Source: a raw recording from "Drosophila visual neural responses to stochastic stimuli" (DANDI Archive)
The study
The authors altered ion channel expression in single cell types of the fly's motion-detection circuit and imaged the direction-selective T4 (light edges) and T5 (dark edges) neurons, to ask how input timing relates to speed tuning. Mi4 is one of the inhibitory inputs to T4.

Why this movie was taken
It is one of many recordings across genotypes. By its label (T4T5_GC6f_Mi4) this living female fly is a genetic control: Mi4 driver, no manipulation. T4 and T5 express GCaMP6f, brighter when calcium rises. Left: fluorescence, fixed contrast. Right: dF/F against each pixel's 25th percentile in this clip, -46.2% (black) to +498.3% (white). The clip covers 0 to 59.69 s (195 frames, each averaging 4 raw frames; first 780 of 12762), assuming 13 Hz; the header's 3 Hz is taken as an error. Averaging blurs fast events. Visual stimuli were used, but what was shown when is not stored. Stripes or uniform flicker are probably stray stimulus light. Frames appear already motion-corrected; 69 raw frames were shifted back, so black margins and jumps can occur. Scale and orientation are unknown.

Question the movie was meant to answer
When, where and how strongly does calcium change in T4 and T5 of this control fly during the visual session, if at all?

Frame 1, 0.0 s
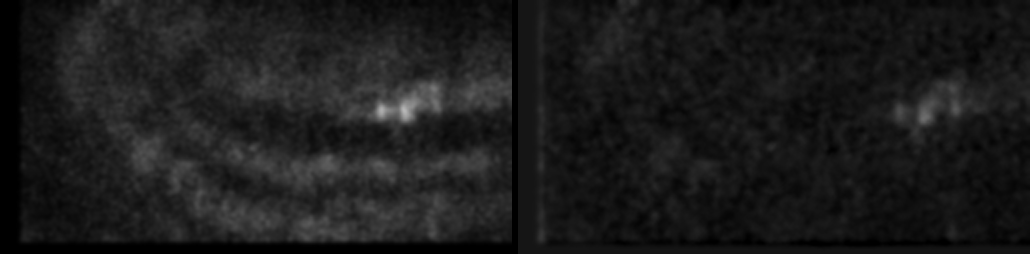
T4 and T5 are the first direction-selective neurons in the fly's ON and OFF motion pathways. T4 dendrites in the medulla compare excitation from Mi1 and Tm3 with differently timed input from Mi9 and from the inhibitory cells Mi4, C3 and CT1. T5 dendrites in the lobula make a similar comparison for dark edges. Four subtypes of each, tuned to four cardinal directions, send axons into four separate layers of the lobula plate, retinotopically arranged. The curved, roughly parallel GCaMP6f bands here are most likely those terminal layers, bending together at one edge of the neuropil, though without an orientation I cannot assign directions, nor separate T4 from T5 where their terminals intermingle. Mi4 itself is unlabelled. Its timing is unmanipulated in this control, so the recording provides a normal reference for speed tuning.

At the start most of the array is near its resting calcium level, with dim bands and almost flat dF/F. One short stretch of a single band is already active: a few neighbouring varicosities stand out in both raw fluorescence and dF/F, while the facing layer is quiet. Such confinement would fit a local stimulus in the preferred direction of one subtype, but spontaneous activity is also possible because the stimulus timing is unknown.

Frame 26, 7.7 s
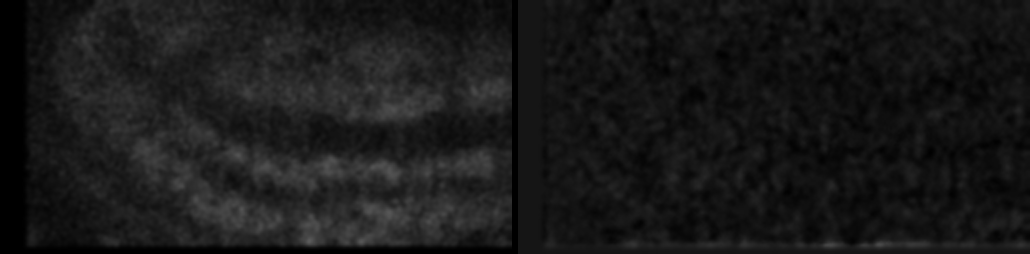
The active terminals return to rest and the whole array then stays quiet. The bright varicosities lose much of their signal within 0.3 s, and that stretch is near baseline by 2.5 s. A fall within a second or two fits brief drive that has ended, with pumps and exchangers clearing calcium and GCaMP6f unbinding; sustained input would have kept the terminals bright. From 0.6 to 1.8 s a weaker, patchy rise also spreads through all the layers and is largely gone by 2.5 s. The layers sit slightly displaced along their length then, and other flies in the study show a diffuse rise at about the same time. Displacement and stray stimulus light therefore explain this rise better than a calcium response shared by several subtypes.

From 3.7 to 7.7 s the layers show only their resting fluorescence, and the diffuse background is also at its lowest. T4 and T5 are known to respond weakly without motion, so this silence probably reflects a dark or stationary display, though the stimulus is unknown. It gives a low baseline for judging later responses.

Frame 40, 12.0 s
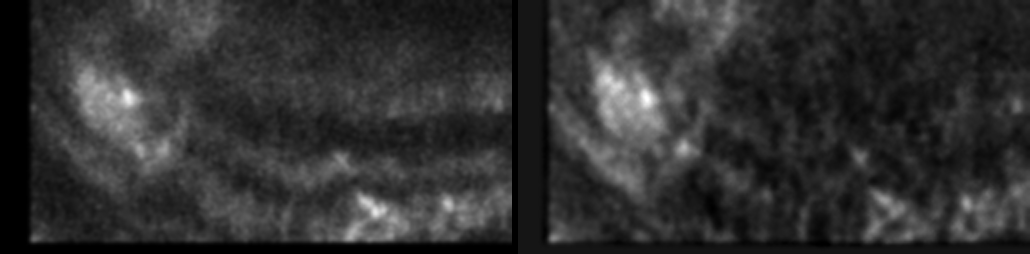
The quiet period ends as T4/T5 arbors become active band by band. At 8.3 s a patch brightens in a fainter fourth band, just beyond the innermost of the three clear layers, with only a faint spot in the outermost layer; the innermost layer itself rises little. The fourth band runs parallel to the others, so it is probably the remaining lobula plate layer, although T4 or T5 dendrites are possible. The patch peaks near 9.2 s and has faded by 10.8 s, while outer-layer varicosities strengthen to a peak near 10.5 s. This sequence fits motion that drives one direction-tuned subtype and then another. The diffuse background climbs over the same seconds, here and in other flies of the study, so the display was probably getting brighter.

From 11.4 s a compact mass grows at the upper curved edge and is strong by 12.0 s. Thin, neurite-like streaks appear with it and the layers slip slightly sideways, so movement may add to its dF/F. Its growth in both raw signal and dF/F makes calcium entry into these arbors the likelier main cause. The alignment jump at 10.2–10.5 s left the layers in register and did not produce it.

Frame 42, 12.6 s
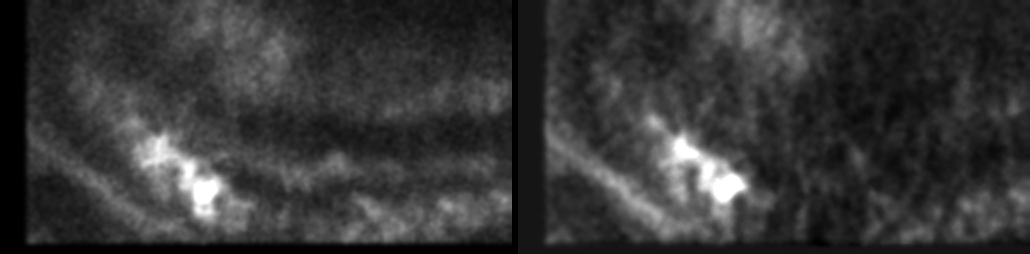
A wave of calcium is sweeping through T4/T5 terminals along the curved edge. Individual varicosities stay in place and light up in order. One that is only faint at 12.0 s saturates the dF/F scale at 12.3 s, its next neighbour follows, and by 12.6 s the peak lies farther along the same layer while the first-activated stretch has dimmed. Because the lobula plate preserves retinotopy, this is what a moving edge would produce as it crosses successive receptive fields, though the stimulus is unrecorded. Another control fly, imaged in nearly the same plane, shows the same wave in the same sense at the same moment, so visual drive is much likelier than spontaneous activity.

A fainter patch in the fourth band advances roughly in parallel, probably another layer driven by the same motion, although dendrites are possible. The thin outermost band also strengthens, while the earlier active varicosities farther along the outer layer fade.

Tissue shift may affect the amplitudes, but cannot easily explain fixed varicosities brightening in sequence.

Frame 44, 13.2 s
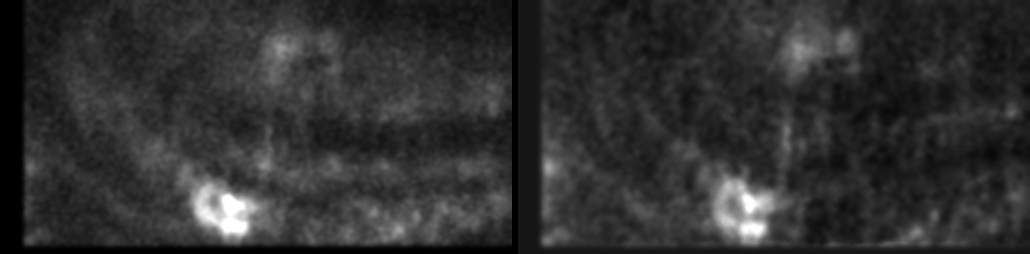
The calcium wave is still passing along the T4/T5 terminals, and the varicosities behind it recover quickly. The first-activated stretch loses most of its signal by 12.9 s and is near baseline at 13.2 s, as expected if drive to those terminals has ended and GCaMP6f reports calcium clearance within a few hundred milliseconds. Ahead of it, neighbouring varicosities light up around an unlabelled gap. The entry side dims first while the far side stays near saturation, so the activity is passing through fixed terminals. The gap could be a tangential-cell neurite or trachea, though a labelled soma with a dark nucleus is possible. The thin outermost band also fades.

In the fourth band, activity condenses into a compact patch, then a neighbouring spot brightens at 13.2 s, again in the same direction. A thin process running from that band across the other layers now rises in dF/F. T4/T5 axons do cross layers on the way to their own, so this could be an axon supplying terminals in the fourth band. Active dendrites joined by an axon remain possible, because the connection is not traced.

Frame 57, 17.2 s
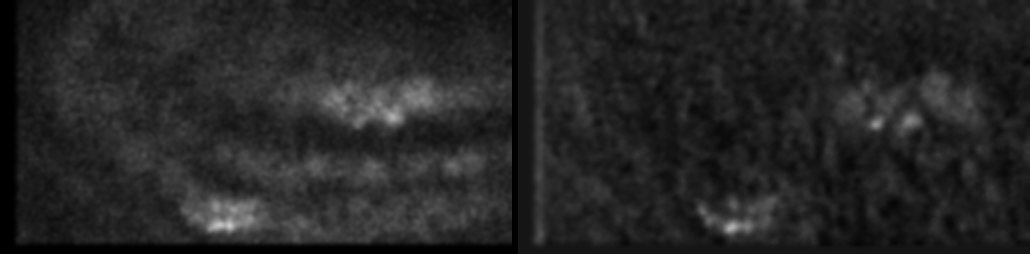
The strong wave ends and T4/T5 activity redistributes, with weaker calcium lingering at the curved edge while the innermost layer becomes active. By 13.8 s the edge terminals have fallen well below saturation, and the separate patch and thin process have disappeared together. Linked arbors losing their drive would do this, but the alignment also shifts here, so both structures may simply have left the plane; their common disappearance is weak evidence for a connection.

The remaining edge varicosities stay raised and strengthen slightly until 16.6 s before dimming. GCaMP6f decays too fast for this to be leftover signal, so continuing or repeated drive is likely, though a shifted plane could add a steady offset. The former ring has opened into separately fading pieces, making a labelled soma less likely.

In the innermost layer, one varicosity at 14.5 s is followed by a broader cluster by 17.2 s. A stretch of the outer curve rises briefly around 15.4–16.0 s. This shift between layers fits drive moving to another direction-tuned subtype, perhaps as the unrecorded stimulus changes direction.

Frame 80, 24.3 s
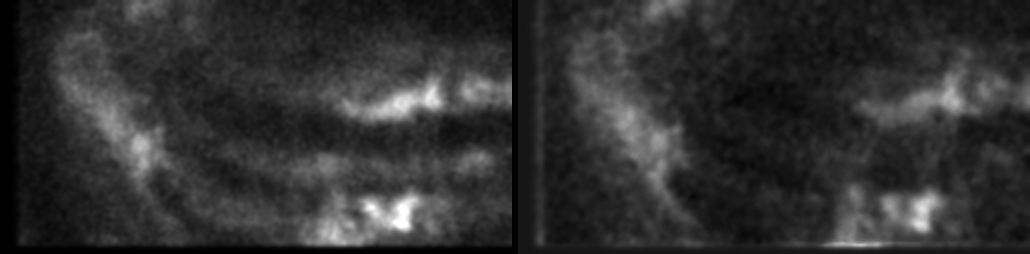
The innermost-layer response peaks and ends, T4/T5 fall quiet, then a stronger, more widespread activation begins. The innermost terminals brighten together until 18.8 s and are back near baseline by 19.7 s, while the curved-edge varicosities also fade. A few middle-layer varicosities rise weakly at 19.7 s, and by 20.9 s almost everything is at rest, probably a gap in effective motion drive.

From 21.8 s the innermost and outermost layers rise together, joined from about 22.5 s by part of the fourth band, while the middle layer barely changes. Opposite directions are known to drive adjacent layers, so this layer-selective pattern could reflect diagonal motion or successive directions blurred together. In the outer layer, varicosities beyond an initially bright upright process strengthen by 24.3 s as it dims, possibly another travelling response.

The curved edge lies outside the aligned view from 22.8 to 23.7 s, although the remaining layers keep their register. When it returns at 24.0 s only thin outlines and a spot at its top are raised; by 24.3 s a broad band along the outer curve, with a tapering process, is bright. These arbors therefore switched on within about 0.3 s, as fresh drive would do, though the new linear processes leave room for a small depth change.

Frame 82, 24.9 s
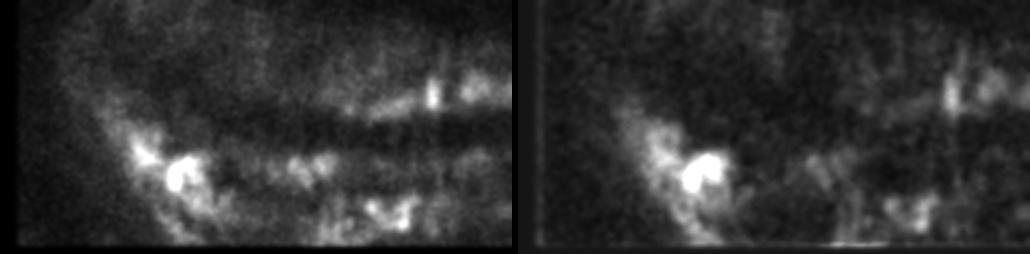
A second calcium wave is travelling along T4/T5 arbors at the curved edge. At 24.3 s activity is diffuse along the upper curve. By 24.6 s it peaks in a cluster farther down while two adjoining varicosities begin to light up, and at 24.9 s those two saturate the dF/F scale and merge as the cluster dims and the upper curve nears rest. This ordered handover, with recovery behind it, fits a moving edge crossing neighbouring receptive fields. The earlier wave passed through about the same region in the same sense roughly 12 s before, so this is probably a second edge moving in the same direction, though timing is unrecorded. The other control fly shows it at the same moment.

The broad band at 24.3 s was the early part of this wave, although slight tissue shift, with thin processes appearing at 24.6 s, may affect its amplitude.

The innermost and outer layers weaken but remain active, and a few middle-layer varicosities rise modestly at 24.9 s, perhaps as drive starts reaching another subtype.

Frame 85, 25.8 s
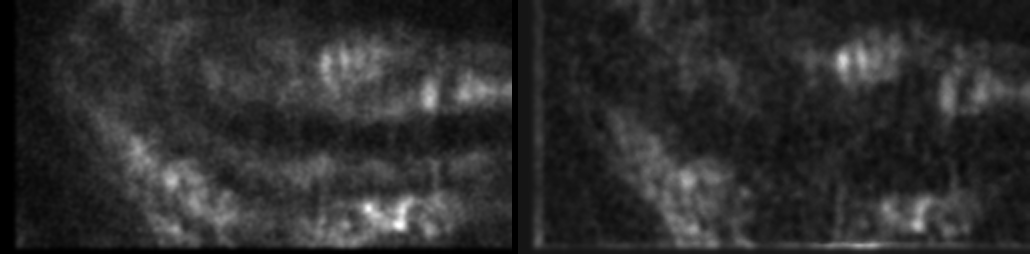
The second wave passes the curved edge and continues along the fourth band, the fainter one beyond the innermost layer. At the edge the two saturated varicosities shrink to small cores by 25.2 s as calcium rises in adjoining processes. A small varicosity farther along is relatively prominent at 25.5 s and almost gone by 25.8 s, leaving a diffuse elevation well above baseline. This again fits drive moving on to later receptive fields, followed by calcium clearance over a few hundred milliseconds, with some drive continuing.

In the fourth band, faint parallel processes appear at 25.2 s, strengthen by 25.5 s and form a striped patch by 25.8 s, with activity extending away from the curved edge. The first wave advanced in this sense along the same band, so these regularly spaced stripes are probably neighbouring columnar arbors recruited in turn by similar motion. They may be terminals of one subtype; dendrites are possible, since their identity is untraced.

The middle layer's modest rise fades by 25.8 s, so it was brief rather than the start of a strong response from another subtype. Parts of the innermost and outer layers stay active, suggesting continued drive there.

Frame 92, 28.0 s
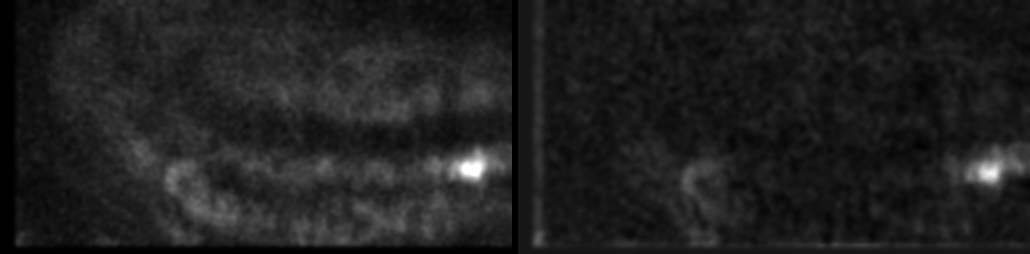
T4/T5 activity leaves the inner and outer layers and concentrates in a small group of middle-layer terminals. In the striped patch of the fourth band, calcium spreads away from the curved edge at 26.2 s, then at 26.5 s is strongest along an upright process leading toward the innermost layer, while the first stripes dim. This onward movement supports neighbouring arbors being recruited in sequence, and the process could be an axon reaching them, though the connection is not traced. The innermost and outer layers are near rest by 27.4 s.

A middle-layer cluster is only faint at 26.5 s, strong by 27.1 s and bright through 28.0 s, while the rest of that layer stays quiet. Lasting about a second, this suggests maintained or repeated local drive to another direction-tuned subtype, perhaps after a stimulus change.

The curved-edge varicosities rebrighten at 26.2 s, so some drive continued there; they now fade to a weak rim around the unlabelled gap.

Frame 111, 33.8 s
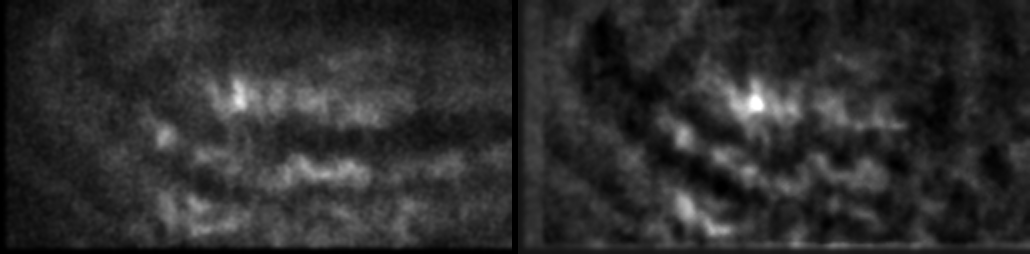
T4/T5 return to rest, then a third burst begins along the innermost layer while the image slips sideways. The middle-layer cluster dims by 28.9 s and is close to baseline by 29.8 s, when a short innermost stretch rises only slightly. The curved-edge terminals keep a weak elevation until about 30.8 s, and by 32.0 s dF/F is flat everywhere, with the diffuse background low as well. All visible layers falling silent together suggests effective motion drive has stopped. At 32.9 s one outer-layer varicosity and one middle-layer spot rise faintly.

At 33.2 s, with the layers still in register, a stretch of innermost terminals brightens. By 33.5–33.8 s the peak in that layer lies much closer to the curved edge, with one spot bright in raw signal and the first stretch fading; a middle-layer stretch and small spots at the curved edge rise too. This fits drive crossing successive receptive fields toward the edge.

From 33.5 s the layers are displaced along their length, and bright dF/F bands alternate with dark ones where labelled layers lie over normally dim gaps. Much of the widespread dF/F pattern is therefore displacement, but the peak travels much farther than the layers slip.

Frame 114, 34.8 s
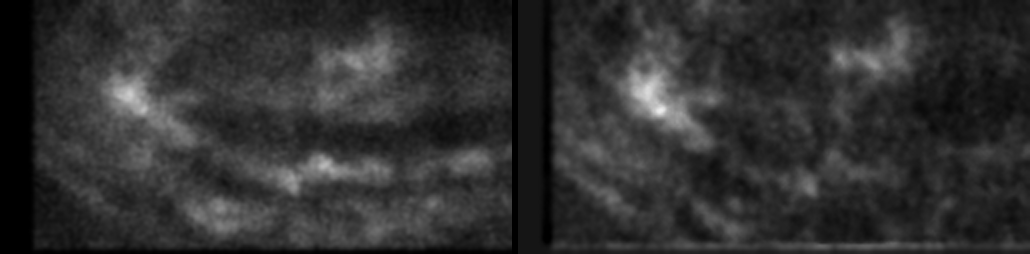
The third burst of calcium runs through the T4/T5 arbors around the curved edge and up the curve. Outer-layer varicosities around an unlabelled gap, modestly active at 33.8 s, saturate dF/F at 34.2 s, fall by 34.5 s and are near baseline by 34.8 s. In the next layer inward, a varicosity brightens at 34.2 s, then activity extends up the curve, peaking in a broader mass at 34.8 s as the starting stretch dims. The bright innermost terminals are spent by 34.5 s, so drive has passed from that layer to the edge and then up it. This is the opposite sense to the first two waves and fits an edge moving the other way across the same receptive fields. The other control fly shows a weaker spread up the curve at the same moment.

The layers stay displaced along their length at 34.2 s and are nearly back by 34.8 s, which is why the dark dF/F bands fade. Such displacement can alter amplitudes, but cannot carry activity from one layer to another and up the curve.

A separate patch in the fourth band also strengthens from 34.2 s. It does not travel with the wave, so it may be another subtype or dendrites under local drive.

Bursts near 12, 24.5 and 34 s strengthen the case for repeated stimulation.

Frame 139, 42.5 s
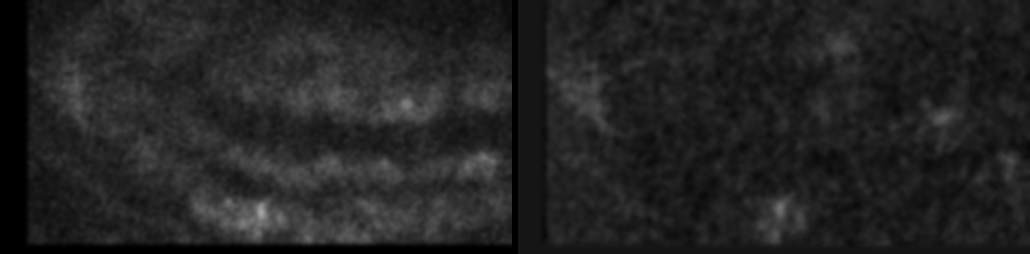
The third burst leaves the curved edge, and local T4/T5 activity persists in the middle layer and fourth band before most of the array quiets. The wave reaches the top of the curve at 35.4 s and has largely gone by 36.0 s. A group of middle-layer varicosities, already raised when the burst began, stays strongly active; by 37.2 s calcium is concentrated in one of them, with a weaker rise farther along the layer. Because this group rose with the burst, it is probably another part of the response to the same stimulus rather than a delayed second one.

The fourth-band patch peaks at 35.4 s, falls to about a third by 36.6 s and peaks again at 37.2–37.5 s. Two separate rises mean its drive was renewed, since leftover GCaMP6f signal would only decay. The other control fly has a bright patch in a matching place at 36.6–37.5 s, so the drive is probably visual. It and the middle-layer group have mostly faded by 38.8 s, which fits a shared stimulus but does not show that they are connected.

Afterwards one outer-layer cluster near the curve strengthens from about 40.0 to 41.5 s and stays raised, with a weak rim higher on the curve. The rest is close to rest at 42.5 s. Drive is therefore local at this point rather than absent, unlike the full silence near 32.0 s.

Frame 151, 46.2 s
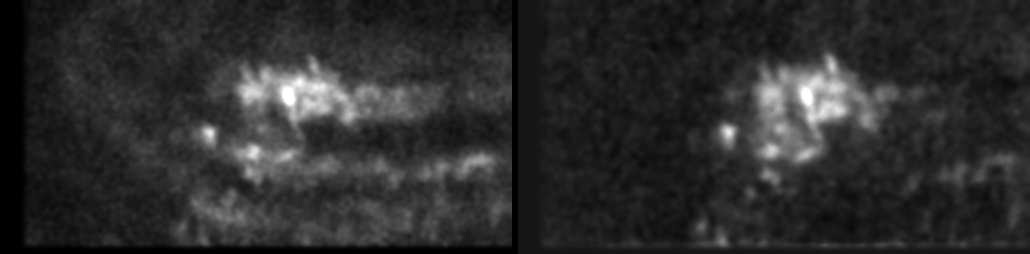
T4/T5 pass from near silence into a fourth strong burst, again starting in the innermost layer. The outer-layer varicosities that were still raised at 42.5 s stay active until about 44.0 s, and by 44.9 s dF/F is almost flat. At 45.5 s a stretch of innermost terminals switches on, with only a faint spot in the middle layer. By 46.2 s the peak has moved along the layer toward the curved edge, nearly saturating one varicosity, while the far end of the first stretch dims. This fits drive crossing successive receptive fields in the same sense as the third burst. The other control fly shows the same advance at the same moment.

Calcium also rises at the middle layer's near end, in an isolated spot by the curved edge and in thin processes spanning the usually dim gap between the layers. These may be axons or terminals at the layers' entrance, though a small depth shift could help expose them. The layers otherwise keep their arrangement, so movement alone is unlikely.

Bursts near 12, 24.5, 34 and 45.5 s further support repeated stimulation, with the last two running opposite to the first two.

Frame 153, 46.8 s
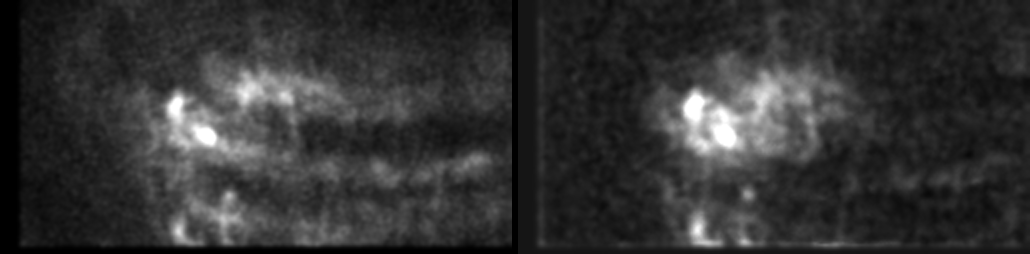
The fourth burst moves on from the innermost layer to the T4/T5 terminals at the curved edge. The innermost stretch is broadly active until 46.5 s, then dims while still well above baseline. The isolated edge varicosity keeps its place and strengthens until it saturates dF/F, and a neighbour that was only faint at 46.5 s saturates by 46.8 s. That spot at 46.2 s therefore now looks like the front of this activity reaching the edge. The handover, with decline behind it, fits a moving stimulus reaching later receptive fields, although recruitment of a different direction-tuned subtype at the edge is also possible.

The outer layer's end near the curve also rises at 46.5 s and stays partly active, so more than one layer is being driven. The farther middle layer remains weak. Fine structure blurs at 46.5 s as the alignment shifts, so movement probably contributes to the innermost layer's apparent drop, but not readily to two discrete varicosities becoming so bright.

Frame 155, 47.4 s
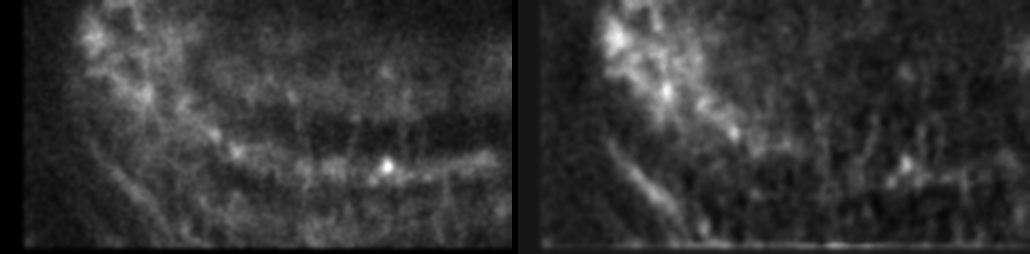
The fourth burst moves farther along the T4/T5 arbors, up the curved edge. The two saturated varicosities shrink by 47.1 s as an elongated process farther up the curve brightens. By 47.4 s activity is spread over a patchy network still farther along, and the earlier stretch has dimmed to a few spots. Most of the innermost layer has fallen close to rest. This onward handover fits a moving stimulus reaching later receptive fields, in the opposite sense to the first two waves.

Fine processes crossing the dim gap and a smooth strand outside the curve appear together. A small depth change could expose them, and the layers do slip slightly along their length. However, a comparable strand was visible here during the first and third bursts, and the other control fly shows the same climb up the curve and a similar strand at the same moment. Calcium in an axon bundle driven by the stimulus is therefore at least as likely, although stimulus-evoked movement could also recur.

The farther middle layer keeps its arrangement, and one varicosity there rises from about +30% to +100% dF/F by 47.1 s and stays bright, probably local drive to another direction-tuned subtype.

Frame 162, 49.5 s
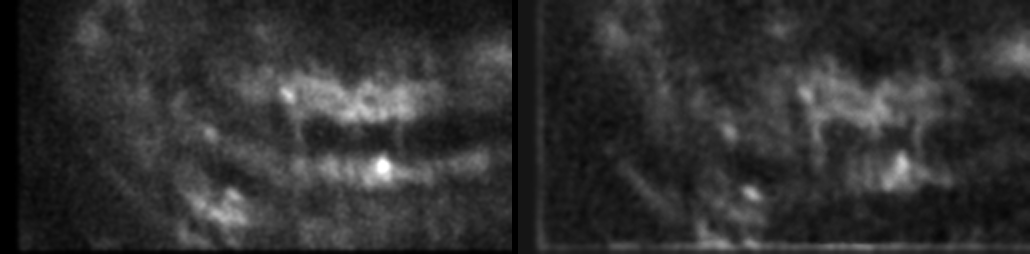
The fourth burst ends at the far end of the curve, and T4/T5 calcium then rises in several layers. The patchy edge network dims by 47.7 s while one cluster at its far end saturates dF/F. That cluster weakens from 48.0 s and is little more than half its peak by 48.6 s, as expected when drive passes on and calcium is cleared, with some drive or background remaining. Because this handover occurs while the gap-crossing processes stay in view, a change of depth does not explain it. The smooth strand also fades.

Innermost terminals begin to brighten at 48.9 s and form a broad active stretch by 49.2–49.5 s. The outer layer's end near the curve rises with them. In the middle layer, the bright varicosity keeps climbing until about 48.9 s and stays high, with its neighbours also raised, so continuing local drive is likely. This resembles the innermost response after the first burst, perhaps a stimulus change recruiting other direction-tuned subtypes. Upright processes between the innermost and middle layers are probably axons crossing the gap.

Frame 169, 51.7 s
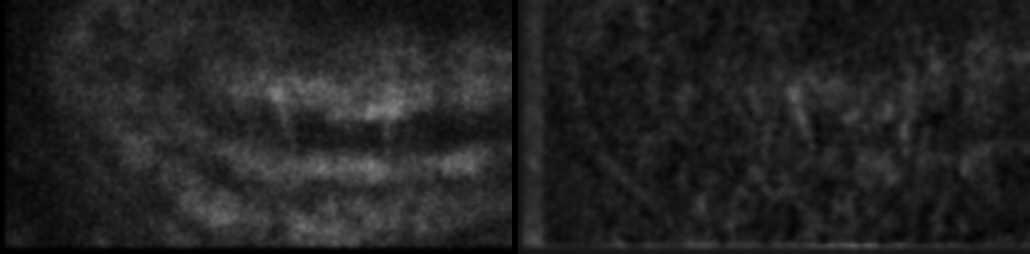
T4/T5 activity peaks across several layers and then declines almost together. The innermost terminals are strongest at 49.8 s, with a spot high on the curved edge also active. In the middle layer, the dominant varicosity is dimming by 50.5 s as terminals farther along rise briefly, so drive there may still be moving to later receptive fields. From 50.5 to 51.7 s the innermost, middle and edge terminals all fall, the innermost to about a quarter of its peak. Such a shared decline suggests effective motion drive stopped for several subtypes at once, with GCaMP6f reporting calcium clearance over the following second. The diffuse background also falls, here and in other flies of the study, so the display was probably dimming.

The upright processes fade in step with the innermost terminals and are still faintly visible at 51.7 s. That is what calcium in axons supplying those terminals would do, but a gradual return of the usual plane could look similar.

The middle varicosity now matches its neighbours, so its brightness was activity rather than a bright resting structure.

The four bursts began 10 to 13 s apart, which suggests timed presentations.

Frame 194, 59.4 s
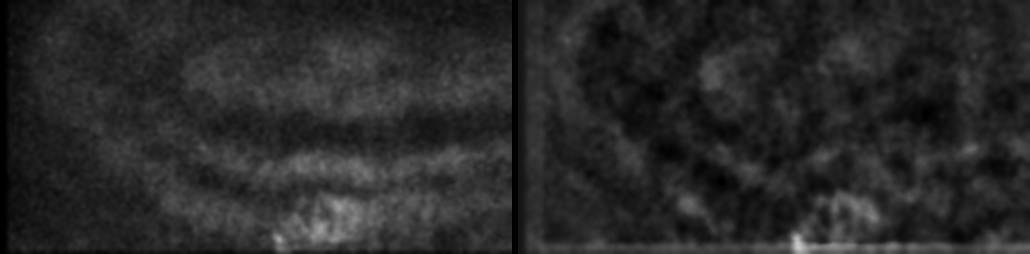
T4/T5 stay quiet for about four seconds, then a weaker, more local activation begins. The upright processes vanish from raw fluorescence and dF/F by about 53 s, together with the last innermost signal. Falling calcium in axons and a return of the usual plane would both do this, so their identity stays open. The layers hold their resting pattern through 55.4 s, so low effective motion drive is likely.

At 56.9 s a short stretch of middle-layer terminals nearest the curved edge brightens in place, strong evidence of local calcium entry. By 58.2 s it has shrunk to one weaker spot while an outer-layer cluster and the fourth-band patch rise. These are the same two sites that became active at 8.3–9.5 s, in a closely similar pattern about 48.6 s later, and the diffuse background climbs again as it did then. The other control fly repeats its own early pattern after the same delay. The stimulus sequence has therefore probably restarted, with the same direction-tuned arbors answering the same motion.

At 59.4 s the fourth-band patch has weakened, but the outer-layer cluster remains bright in raw signal and is probably still active. From 59.1 s the layers are displaced along their length, with alternating bright and dark dF/F bands, so displacement probably explains much of the wider rise.

